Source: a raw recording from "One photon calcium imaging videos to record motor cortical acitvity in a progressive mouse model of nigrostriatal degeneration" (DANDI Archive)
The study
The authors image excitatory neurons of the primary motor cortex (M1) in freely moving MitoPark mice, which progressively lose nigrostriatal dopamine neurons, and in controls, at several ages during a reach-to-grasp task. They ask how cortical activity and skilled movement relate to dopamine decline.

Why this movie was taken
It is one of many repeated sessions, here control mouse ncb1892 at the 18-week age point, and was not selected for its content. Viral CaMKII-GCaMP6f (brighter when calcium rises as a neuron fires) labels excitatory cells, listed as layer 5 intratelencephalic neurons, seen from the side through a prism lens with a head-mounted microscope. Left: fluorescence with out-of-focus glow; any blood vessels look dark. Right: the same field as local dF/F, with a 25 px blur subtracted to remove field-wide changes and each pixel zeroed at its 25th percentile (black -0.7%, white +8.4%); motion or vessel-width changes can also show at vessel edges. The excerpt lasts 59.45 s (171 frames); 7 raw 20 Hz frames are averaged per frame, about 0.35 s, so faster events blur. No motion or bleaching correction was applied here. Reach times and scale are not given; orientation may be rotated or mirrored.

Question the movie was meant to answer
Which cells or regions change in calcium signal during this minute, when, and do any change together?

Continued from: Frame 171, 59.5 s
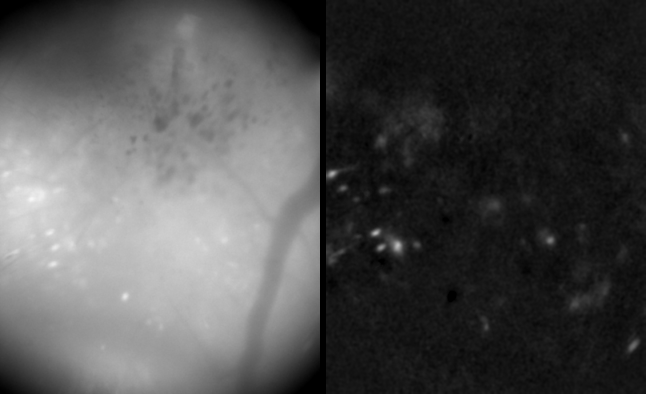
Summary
In this control M1 patch, excitatory neurons listed as layer 5 intratelencephalic brighten as firing lets calcium in and dim as it is cleared. From other work, such cells link cortical areas and striatum and carry skilled-movement signals (PMC10601372, PMC8906739). Activity was sparse and kept changing members. Two cells of one loose group led at 0 s, and small hazy-side neighbours rose together around 4.2 s. The lowest bright cell and a cell next to the vessel were brightest at 12.2 s. A central cell built up from 14.7 to about 18.5 s. The lower elongated hazy-side cell rose in steps from about 20 s and stayed high from 24 to 35 s; its upper neighbour joined at 32.5 s, surged again near 37.8 s and faded through the late forties. Several cells rose within about a second near 33.6, 37.1 and 52.5 s, with contraction to the central cells at 41.3 s. At the end, activity passed between hazy-side edge cells while diffuse glow spread nearby. Signals that hold or climb for seconds need repeated firing; the smooth tails that follow may partly be slow clearance.

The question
The movie answers this partly. It shows clearly which compact cells change and when: the lowest bright cell, the two elongated hazy-side cells, the central cells and those near the vessel switch state repeatedly, in raw fluorescence too. Activity recurs most on the hazy side. Some cells rise close together, but onsets differ and partners change. At most 9–10 of 66 sources started within about a second, a peak that randomly shifted onset times also reach, although about ten truly synchronous cells would have been detected; overall clustering was borderline at most. So I saw no fixed pairing or field-wide event, and weaker coordination remains possible. Tissue shifts stayed below one pixel and did not track the number of onsets. Blurred sources, clipped peaks and 0.35 s averaging limit the timing. One control minute without reach times cannot address movement or dopamine decline.

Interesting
1. Two adjacent elongated cells hold high calcium for about ten seconds each, overlapping at 35.7 s. By 48.6 s the lower is at rest while the upper is still raised. Each rose in more than one step, so repeated bursts are likely. Changing input or local inhibition could separate them. The sequence is clear; the mechanism is a guess. Paired electrical recording, or silencing local interneurons, could test it.

2. The compact central pair hands over activity near 42 s, rises within half a second around 45.1–45.5 s, then separates again near 52.5 s as only the left cell bursts. Neighbours may share input only in some states. I am moderately sure of the timing, but light from one cell may leak into the other. Two-photon imaging and shuffled correlations over longer recordings could test it.

3. After each burst, calcium signal falls along a smooth, nearly exponential tail, halving in about 2 s typically. The rate looks cell-specific: about 1.3–1.4 s both times in an upper edge cell, but 4.3–4.4 s both times in a cell next to the vessel. GCaMP6f itself lets go in tens of milliseconds at 37 °C in vitro (PMC5138832). Slow clearance, buffering by abundant indicator, or stereotyped tapering of firing could each explain this. I am fairly sure of the rates, not the cause. Simultaneous spike recording, or comparing cells by expression level, would separate them.

